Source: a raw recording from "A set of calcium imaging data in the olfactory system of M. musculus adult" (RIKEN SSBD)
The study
In vivo two-photon GCaMP imaging of sensory neurons, their axon terminals in glomeruli, and mitral/tufted cells in adult mice, comparing activity during nasal airflow (natural breathing, artificial sniffing or continuous flow) and during odors at several dilutions.

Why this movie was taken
It is one recording of that collection, of the olfactory bulb of a living, tracheotomized mouse under artificial sniffing (one 0.6 s cycle, inferred), with butyric acid 1:100 (dilution inferred from the file name). GCaMP3 reports calcium in mitral/tufted cells, inferred to be their dendrites in glomeruli. Both panels show the same 509 x 509 µm field. Left: fluorescence (gray). Right: dF/F against the mean of 48-53 s; black no change, red to yellow to white increases, blue to cyan decreases. 88 frames, 0.429 s apart, 3-frame running mean, cover 39.9-77.3 s of an 81 s recording. Stimulus times are not recorded; odor onset near 55 s is inferred from other sampled trials, and offset is unknown. There is no motion or bleaching correction. Sniffs cannot be resolved, and fast flicker may be aliasing.

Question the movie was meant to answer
Does calcium signal in the field change around the presumed odor period, and if so where, when and in which direction?

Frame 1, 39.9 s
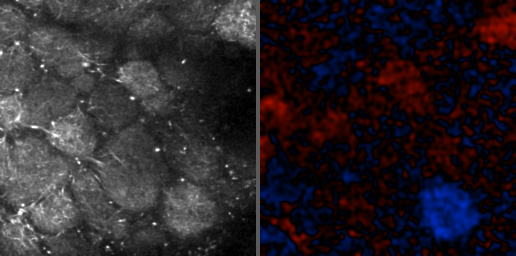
We are looking at the glomerular layer of the olfactory bulb, where axons from sensory neurons sharing one odorant receptor converge on a rounded knot of neuropil and excite the apical dendrites of its mitral and tufted cells, while local interneurons restrain them. GCaMP3 in the mitral/tufted dendrites probably outlines the packed, round glomeruli here. The bright fibres running between and into several of them are probably dendritic trunks, and their unequal resting brightness could reflect expression or depth as much as calcium. Artificial sniffing draws air over the nose rhythmically, and airflow alone can drive some sensory neurons in other work (PMC12506969), so the bulb need not be silent without odor. Butyric acid, a short-chain fatty acid of a class that activates dorsal glomeruli in other work (PMC9352350), should test which of these units are excited or suppressed.

The network is now before the presumed odor. Calcium already differs between glomeruli: one large glomerulus beside the sparsely labelled area sits clearly below its own 48–53 s reference across its whole outline, about 12%, while several others, including the upper-corner one, sit above theirs. Such glomerulus-wide differences probably show sniff-driven input shared by each unit's dendrites. The field is scanned line by line, and the low glomerulus is reached about 0.3 s after the raised upper corner, half an inferred sniff, so the two may be caught at opposite points of one shared cycle. The low value therefore does not show inhibition.

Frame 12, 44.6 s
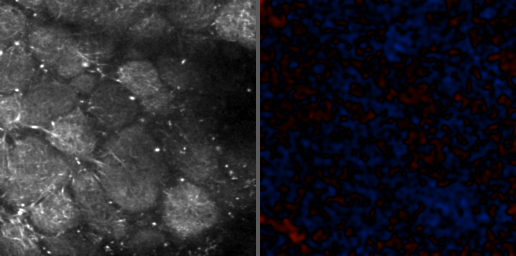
The mitral/tufted network is idling around its baseline, with no sustained response before the presumed odor, but some glomeruli keep a small rhythm. The glomerulus beside the sparsely labelled area is near reference by 40.8 s, then wavers slightly below it, and the glomeruli that started high also fall back by 40.8 s. One in the upper middle and one in the upper corner rise again at 42.9 s, while the low glomerulus is mildly down, then fade by 43.8 s. These swings of a few percent recur about every 1.5 s, as a 0.6 s sniff should when it is sampled every 0.43 s. Averaging over three frames also shrinks such a rhythm about fivefold, so the true calcium swing per sniff is probably larger. The first frame apparently averages fewer scans, which may be why its differences looked so deep.

Because whole glomeruli shift together, sniff-driven input shared by their dendrites is the likely source. The upper units are scanned about half a sniff before the low one, so their opposite signs need not mean opposite activity, and lateral inhibition is not shown. The recurrent rise along bright fibres at the lower edge may be slight tissue movement rather than calcium.

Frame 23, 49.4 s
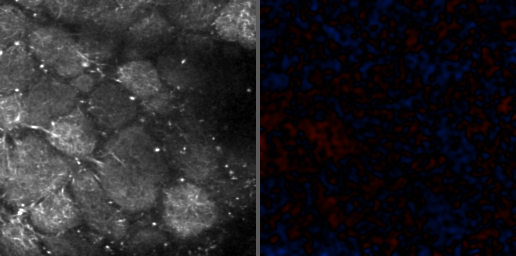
The mitral/tufted network is still idling before the presumed odor, with brief, weak calcium changes in individual glomeruli and no sustained response. The glomerulus entered by the bright trunk-like fibres dips at 45.5 s, is faintly low at 48.5 s and slightly high at 49.4 s. The large glomerulus below it rises at 46.3 s and fades by 47.6 s, as one at the left edge becomes modestly high. In the upper-corner, upper-middle, trunk-entered and sparse-side units the changes keep the same 1.5 s beat, which fits a sniff rhythm slowed by the sampling. Units that seem to peak at different moments are mostly scanned at different moments, so their order here says little about the order of activity in the bulb.

The fibre-rich lower corner is the strongest site: at 46.8 s its rise fills a rounded, glomerulus-like patch and follows the same beat, so real calcium activity is more plausible than movement, though movement is not excluded. It is gone by 49.4 s. The glomerulus beside the sparse area stays mildly low until 47.6 s, then nears baseline. From 48 s the frames belong to their own reference, which partly explains the quieter map.

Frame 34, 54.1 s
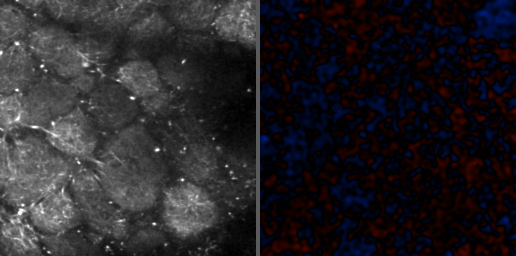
The mitral/tufted network stays near baseline up to the presumed odor onset, with no sustained response in any glomerulus. The large glomerulus below the trunk-entered one rises weakly at 51.1 s, is back near baseline by 51.9 s, and falls slightly below it, along with its trunk-entered neighbour, at 53.2 s. A dim glomerulus at the edge of the sparse area is faintly high at 50.2 s and low at 53.2 s. The upper-corner glomerulus is high at 51.9 s, then low across its outline at 54.1 s.

Much of this flicker is probably sniffing itself. Over the whole pre-odor period a definite set of glomeruli carries the 1.5 s beat, with amplitudes of about 2–3% after averaging: the upper-corner, upper-middle, radiating-fibre, fibre-rich corner and trunk-entered units. The beat shifts along the scan as a true 0.6 s rhythm should, and once scan time is allowed for, these units move nearly together. The dim glomerulus above the trunk-entered one and the large unit below the dark, round one barely take part, so clean airflow appears to drive some receptor channels and not others. The corner dip precedes the presumed onset and belongs to this rhythm, so it should not be read as odor suppression. An odor response must be larger or last longer than these changes to stand out.

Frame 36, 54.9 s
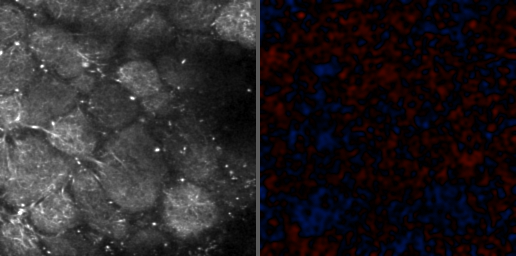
The mitral/tufted network reaches the presumed odor onset without a recognisable response; its glomeruli keep fluctuating weakly in both directions. The upper-corner glomerulus is still low at 54.5 s but has largely recovered by 54.9 s, which supports reading that dip as ongoing flicker. The trunk-entered glomerulus falls slightly below reference at 54.5 s and partly recovers. The bright glomerulus near the fibre-rich corner becomes low over the same interval, as does, by 54.9 s, the one with radiating fibres beside the sparse area.

These dips are probably changes in shared airflow-driven or spontaneous input, possibly aliased. Early odor-evoked inhibition is conceivable but cannot be claimed, because the dips are no larger than earlier ones and the onset time is inferred. The faint rise over much of the upper field crosses glomerular borders, so it is weak evidence for activation of particular receptor channels. The running mean also blurs onset by about a frame.

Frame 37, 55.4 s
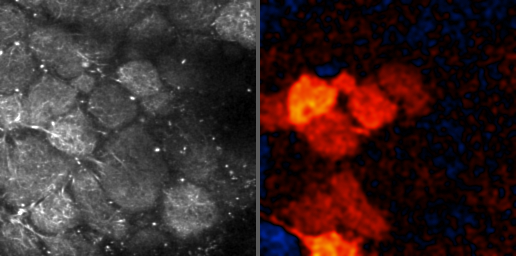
The mitral/tufted network now gives its first clear odor-like response: dendritic calcium rises together across a selected set of glomeruli, far beyond the earlier flicker. Butyric acid has probably reached the nose and driven the sensory axons feeding these units. The strongest rises, nearly 50%, fill the previously dim glomerulus above the trunk-entered one and another at the lower edge. The dark, round glomerulus, a small one between them and the trunk-entered glomerulus rise by about half as much, while the bright one near the fibre-rich corner, its elongated neighbour and the upper-middle unit bordering the dark one toward the sparse area rise more weakly. The trunk-entered and bright units were low just before, which argues against early inhibition there.

Sharp glomerular borders and near-baseline large neighbours favour receptor-channel input over movement or a field-wide change. However, the response stops abruptly at the scan lines just above the leaders. The odor probably took effect partway through a scan, so silence in glomeruli beyond that line cannot yet be read as selectivity or delay. Graded amplitudes elsewhere could reflect receptor affinity, though sniff timing and averaging also shape them.

The fibre-rich corner glomerulus falls at the same time, perhaps through lateral inhibition or reduced sensory input. Because this corner fluctuated earlier, suppression needs to persist to be convincing.

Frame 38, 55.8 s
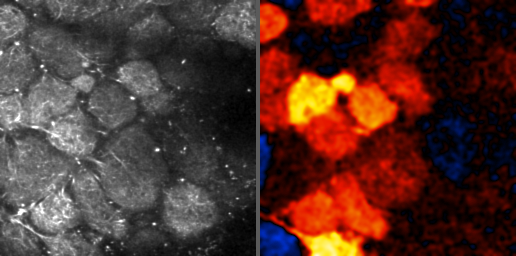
The odor response is growing: mitral/tufted dendrites in the glomeruli that led keep accumulating calcium, and a second set now shows its response. The leading glomerulus, its small neighbour and the lower-edge unit have the largest rises, with the dark, round one behind. The small unit also brightens in raw fluorescence. The bright glomerulus near the fibre-rich corner and its elongated neighbour climb strongly, but the trunk-entered one gains little.

Glomeruli in the upper corner nearest the left edge and along the top edge were near baseline at 55.4 s and are now clearly raised. They lie in the part of the field scanned before the leaders, and everything there was silent one frame ago, so this apparent spread is best explained by odor arriving partway through a scan. In two repeats of this trial the upper units already rise together with the leaders, so a slower sensory drive is not shown for them. The large glomerulus below the dark one is different: it was scanned after odor arrival yet stayed near baseline, and now rises by about 17%, which does suggest a slower response.

The fibre-rich corner falls further, so suppression there gains some support, and a patch cut off at the left edge below the leaders also drops. A dim glomerulus at the sparse edge dips, but it fluctuated before. Lateral inhibition and lost airflow drive remain indistinguishable.

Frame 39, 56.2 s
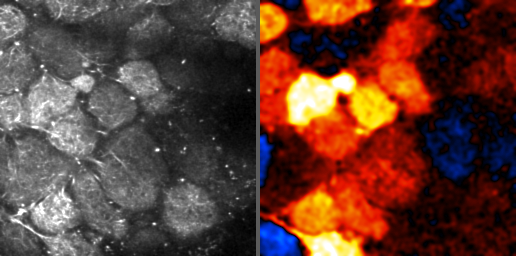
The odor response is still building, but its glomeruli are no longer rising in step. Mitral/tufted dendrites in the leading glomerulus, its small neighbour and the lower-edge unit gain most, and the first two now brighten plainly in raw GCaMP3 fluorescence. The dark, round glomerulus, the unit bordering it toward the sparse area and the bright one near the fibre-rich corner keep climbing, as do the upper-corner and top-edge units; the radiating-fibre unit is at most faintly raised. In contrast, the elongated glomerulus does not change and the trunk-entered one gains little. A steady input spread by averaging would not leave these two behind, so sensory drive or local inhibition probably differs between units, although a trough between sniffs could briefly do the same.

The large, dim glomerulus directly above the leaders stays at or slightly below baseline, which argues against spillover of light or transmitter as the main cause of the pattern.

The fibre-rich corner falls further, to about 22% below reference, a left-edge patch below the leaders reaches about 16% below, and the dim sparse-edge glomerulus remains slightly low. Suppression running alongside excitation is now more convincing in the first two. The corner carried the sniff rhythm before the odor, so either interneuron inhibition or loss of its airflow drive could lower it; movement is less likely because the drop fills whole outlines.

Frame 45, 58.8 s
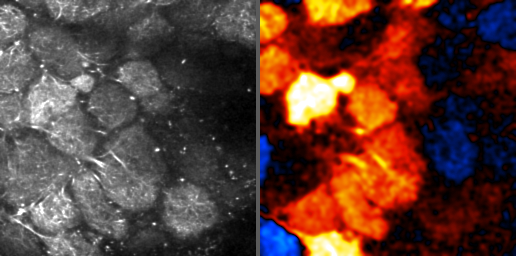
The odor response is now splitting into different time courses, so the bulb's pattern changes even while the odor is presumably still present. Mitral/tufted dendrites in the leading glomerulus peak at about 57.1 s and ease only slightly, and the lower-edge unit declines slowly too. The small neighbour peaks at about 56.7 s and has already lost about a quarter of its raw brightening by 58.8 s, which the saturated map hides. The dark, round glomerulus, the bright one near the fibre-rich corner and the unit bordering the dark one decline after about 56.7 s, the last by more than half, and the trunk-entered one drops from about 37% to 10%. Receptor adaptation, presynaptic inhibition of sensory axons or local interneuron feedback could cut these responses short.

The slow unit is the large glomerulus below the dark one, which builds from about 24% at 56.2 s to 44%. Its elongated neighbour is not slow: it reached its level by 55.8 s and holds there. Fibres crossing the large unit brighten progressively, fitting calcium in dendritic trunks, although a slight focal shift could contribute. The large, dim glomerulus above the leaders also begins a weak rise, to about 12%.

Suppression persists in the fibre-rich corner, the left-edge patch and the sparse edge, strengthening that reading. The upper-corner glomerulus on the sparse side turns low from 57.5 s, but it dipped similarly before odor.

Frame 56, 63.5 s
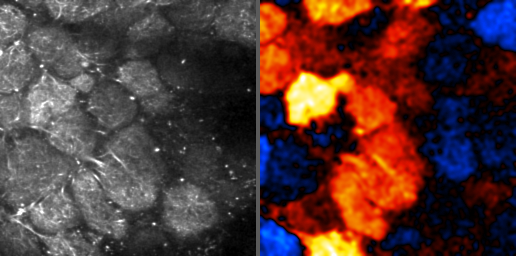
The odor response has become a slow, uneven decay, with glomeruli adapting at different rates. Mitral/tufted dendrites in the leading glomerulus and its small neighbour lose calcium gradually, the small one proportionally faster, while the bright glomerulus near the fibre-rich corner slides almost to baseline. The dark, round unit eases too. In contrast, the late-building large glomerulus below it has stopped climbing and holds, as its early-rising elongated neighbour has done throughout, so the balance shifts toward these sustained units. The large, dim glomerulus above the leaders keeps a weak excess of about 15% while the leaders decline, so light from them is an unlikely cause. No shared abrupt drop marks odor offset; receptor adaptation, which best explained weakened glomerular responses after prolonged odor in other work (PMC4585128), and local feedback inhibition probably shape the decay, though gradual odor loss is possible.

The large glomerulus below the trunk-entered one, raised by only about 10% earlier, sinks below reference from about 62 s. This could be delayed lateral inhibition or reduced airflow drive, but uncorrected bleaching could produce so small and slow a loss. The fibre-rich corner and the left-edge patch stay low, and the sparse-side upper corner deepens for longer than its pre-odor dip, making real suppression there more credible.

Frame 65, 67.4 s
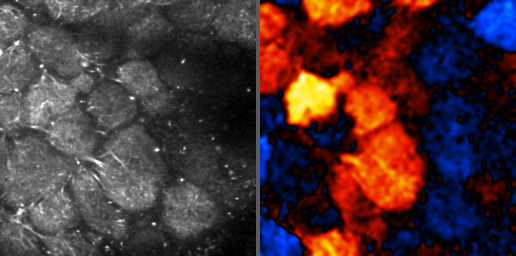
The slow decay breaks at the end of this interval, and sensory drive is probably beginning to end. Mitral/tufted dendrites in the elongated glomerulus hold most of their calcium through 67.0 s, then fall from about 34% to 12% by 67.4 s. Over that step the lower-edge unit loses about a third of its excess, and suppression in the fibre-rich corner starts to lift, from about 26% to 18% below reference. The large glomerulus touching the elongated one stays high, as does the dark, round unit, while the leader declines only slowly.

The strongest changes lie in the part of the field scanned last, just as excitation first appeared at a sharp scan line at onset. Odor leaving partway through a scan would give this pattern, so the leader's delay does not yet show that units switch off at their own times. The large unit was scanned at nearly the same moment as part of the elongated one, so its persistence does suggest slower decay. A loss with sharp glomerular borders, alongside lifting suppression, argues against bleaching or a field-wide focal shift. A local collapse through interneuron inhibition is still possible.

Suppression persists in the sparse-side upper corner and the left-edge patch, and the radiating-fibre glomerulus is now weakly below reference. That could be inhibition or bleaching. The large unit and its trunk-like fibres brighten at 64.0 s, but only briefly.

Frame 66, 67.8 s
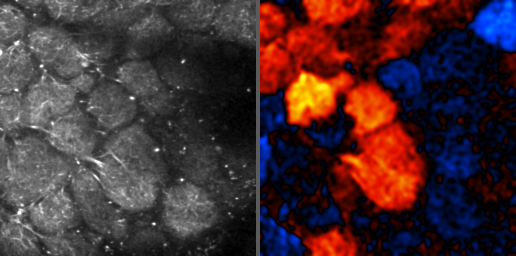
The odor response is now shutting down faster, probably because sensory drive is ending. Mitral/tufted dendrites in the leading glomerulus lose calcium across their whole outline, ending the slow decline. The elongated glomerulus falls further, to baseline, and the lower-edge unit and the small neighbour ease too. The dark, round unit and the large one below it barely change, so prolonged dendritic excitation or slow calcium clearance may sustain them.

At the same time, suppression relaxes clearly in the fibre-rich corner and slightly at the sparse edge, as expected if odor-driven inhibition were lifting, although the upper corner stays low.

The glomerulus bordering the dark, round unit toward the sparse area, still raised by about 11% from its earlier odor response, swings to about 10% below reference and dims in raw fluorescence, while the large, dim one above the leaders rises by about 12 points. Opposite changes argue against bleaching. The swing is larger than the sniff flicker seen before odor, so an effect of odor ending is plausible; rebound inhibition needs a lasting dip.

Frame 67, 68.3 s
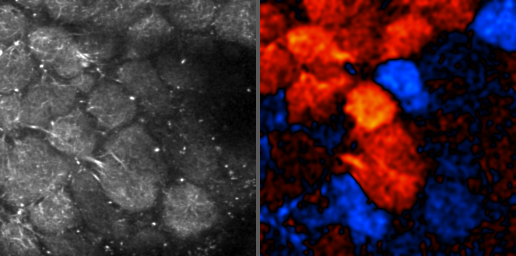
The odor response is now collapsing in its strongest units and overshooting into suppression in others, as expected if butyric acid is leaving the nose. Mitral/tufted dendrites in the leading glomerulus lose most of their remaining calcium and dim in raw fluorescence, while the lower-edge unit drops almost to reference. The elongated glomerulus passes through baseline to well below it. The running mean spreads such steps, so the true shutdown may be sharper.

The dark, round unit still holds, while the large one below it loses about a third of its excess, so sustained input, recurrent excitation or slow clearance probably outlasts the others' drive.

The glomerulus bordering the dark unit sinks further, making post-odor inhibition or lost airflow drive more plausible, though persistence is unproven. Meanwhile, the large, dim glomerulus above the leaders and another near the top rise, and suppression keeps lifting in the fibre-rich corner and the left-edge patch. The large unit below the trunk-entered one recovers to slightly above reference, so bleaching does not explain its earlier loss.

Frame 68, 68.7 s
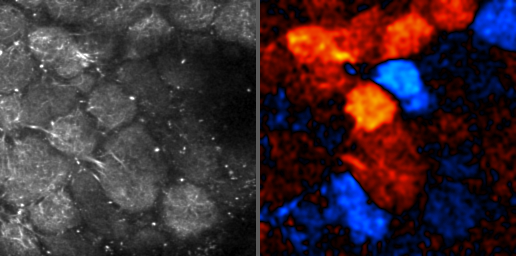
The odor response is nearly extinguished in its leading glomeruli, and the bulb is moving into a different, post-odor pattern. Mitral/tufted dendrites in the leading glomerulus fall almost to reference and dim further in raw fluorescence, while the small neighbour, the lower-edge unit and the upper left-edge ones also fade. The large glomerulus below the dark, round unit now has well under half of its peak signal, yet the dark unit gains calcium, from about 46% to 54%, more than it held late in the odor. The two are therefore not sustained alike: the large one probably clears late, whereas the dark one may receive renewed drive or be released from inhibition as its neighbours shut off.

At the same time, the large glomerulus above the leaders, one near the top and a top-edge neighbour gain calcium, while the unit bordering the dark one sinks further. The elongated unit stays low. Rises and falls with sharp glomerular borders suggest off-responses, through release from inhibition or rebound inhibition, or strongly returning airflow drive; bleaching cannot explain both. Suppression is gone in the fibre-rich corner and in the left-edge patch but persists in the sparse-side upper corner, so they recover separately.

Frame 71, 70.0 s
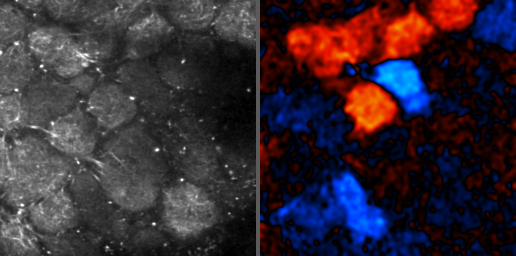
The odor-excited set has now largely shut off, while a second, post-odor pattern persists. Mitral/tufted dendrites in the large glomerulus below the dark, round one lose most of their remaining calcium by 69.1 s and sit near baseline by 70.0 s, fitting the late clearance suggested before. The leading glomerulus goes further, from about reference to weakly below it by 69.6 s, an undershoot that could reflect lingering inhibition, depressed sensory terminals or slow bleaching.

The dark, round unit stays high and eases only slightly after 69.1 s, so continuing input is more plausible than slow clearance alone. The glomerulus bordering it remains deeply low, as does the elongated one, giving post-odor suppression the persistence it lacked. The raised units above the leaders and along the top edge also hold, with only modest easing. Airflow drive returning to some receptor channels while interneurons restrain others could explain this, but neither is shown. Suppression in the sparse-side upper corner finally weakens, and the radiating-fibre glomerulus returns near baseline.

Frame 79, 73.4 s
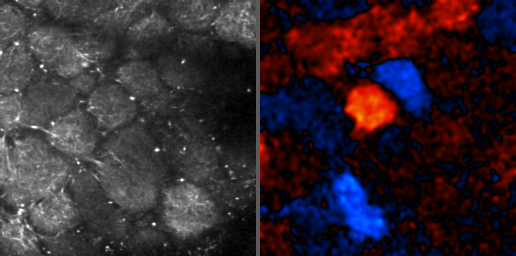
The post-odor pattern is now relaxing, with excited and suppressed glomeruli drifting back toward reference over seconds. Mitral/tufted dendrites in the unit bordering the dark, round one regain calcium steadily after 70.4 s and brighten in raw fluorescence, though they remain low. Over the same time, the raised units above the leaders and along the top edge lose much of their excess. Because opposite signs shrink together, a fading imbalance of input is more plausible than bleaching or focal drift. Residual butyric acid clearing, inhibition wearing off or recovering airflow drive could each contribute.

The recovery is not uniform. The dark, round glomerulus eases only modestly and is still strongly raised at 73.4 s, so its long response probably needs continuing input or recurrent excitation. The elongated one stays almost as low as before, suggesting longer-lasting inhibition or reduced sensory drive. The leading glomerulus also remains weakly below reference, where slow bleaching is still possible.

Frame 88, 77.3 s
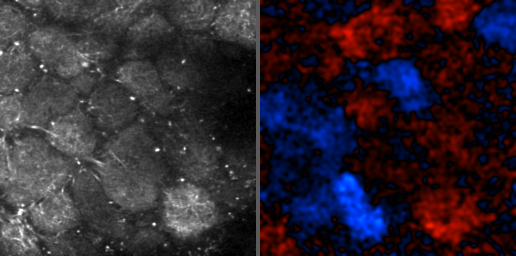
The last strongly excited glomerulus is now letting go, so the odor-linked excitation fades about 20 s after it began. Mitral/tufted dendrites in the dark, round unit lose calcium gradually from 73.4 s, to about 18% by 76.9 s, and only a weak, patchy excess remains at 77.3 s. Over the post-odor seconds this unit also carries the sniff-rate flicker at two to three times its pre-odor strength, so its dendrites were probably still being driven sniff by sniff. That favours fading sensory input, perhaps residual butyric acid on a sensitive receptor, over slow calcium clearance or self-sustained excitation. The final drop is not a reliable step, because the last frame apparently averages fewer scans and shows more of each sniff.

Suppression outlasts it: the elongated glomerulus barely changes, and the unit bordering the dark one recovers only to about 10–15% below reference. Lasting inhibition or reduced airflow drive could hold both down.

Around 77 s, the radiating-fibre glomerulus rises while the sparse-side upper corner falls, the reverse of their signs in the first frame; sniff-driven activity is again visible in these airflow-sensitive units. The trunk-entered unit also sinks below reference, where bleaching or a focal shift could contribute. The bulb has not fully returned to baseline.

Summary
In each glomerulus, sensory axons sharing one odorant receptor excite mitral/tufted dendrites, while interneurons restrain them within and between glomeruli. GCaMP3 shows the net result of this drive and inhibition. From 39.9 to 54.9 s, a definite set of glomeruli fluctuated weakly, most likely with each 0.6 s sniff: the beat of about 1.5 s and its shift along the scan match that rhythm, while the later odor leaders barely took part. At 55.4 s, calcium rose in a selected set of glomeruli. The units above the leaders followed one frame later, mainly because they are scanned first. The fibre-rich corner and a left-edge patch fell. The responses then diverged: the leading glomerulus peaked near 57 s and decayed slowly, its small neighbour decayed faster, others faded early, the elongated one rose early and held, and the large unit built late and held. Between 67.4 and 68.7 s most excitation collapsed, probably because the odor ended. A second pattern replaced it, with excitation above the leaders, a renewed rise in the dark, round unit, and suppression in the elongated unit and in the one bordering the dark unit. This pattern partly relaxed by 77.3 s, although suppression remained in both units.

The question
Largely answered. Calcium clearly changes around the presumed odor period, in both directions and glomerulus by glomerulus. Quiet maps up to 54.9 s are followed by excitation from 55.4 s, strongest in the leading glomerulus, its small neighbour and the lower-edge unit (58.8 s). Suppression is clear in the fibre-rich corner, which sits about 27% low and loses its sniff-rate flicker until the odor ends, and in the left-edge patch, about 20% low. It is weaker but sustained at the sparse edge and builds slowly in the sparse-side upper corner. The 68.3 s frame shows the switch to the later pattern, and 77.3 s its incomplete recovery. Sharp borders and opposite signs argue against movement or bleaching as the main cause, as does a lateral drift below 1 µm. Two repeats of the same field show the same units rising, falling and reversing at nearly the same times. Butyric acid itself is not proven, because stimulus times and a no-odor control are missing.

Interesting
1. The large, dim glomerulus above the leaders rises only slowly, to about 15%, during the main response, then jumps to nearly 40% by 68.7 s. This could be release from inhibition or returning airflow drive. The jump is clear and occurs in both repeats, its cause uncertain. Imaging sensory terminals with a recorded odor valve, with and without GABA receptor blockers, would separate these.

2. The elongated glomerulus reverses from sustained excitation to suppression between 67.0 and 68.3 s, and stays about 25% low to 77.3 s. This may reflect lasting inhibition or depressed sensory release. I am confident of the reversal, which both repeats share, and of a post-odor effect, but not of its mechanism. Varying odor duration while imaging terminals and dendrites together would test it.

3. The dark, round glomerulus outlasts the leaders by several seconds. It rises again as they collapse, from about 40% to 54%, and its post-odor flicker at the sniff rate is about three times stronger than before odor. A sensitive receptor detecting residual odor with each sniff, perhaps freed from inhibition, is my best guess; recurrent excitation alone fits less well. The time course is clear, the mechanism a guess. Measuring odor with a photoionization detector, testing dilutions and blocking glutamate receptors while imaging terminals would distinguish these.

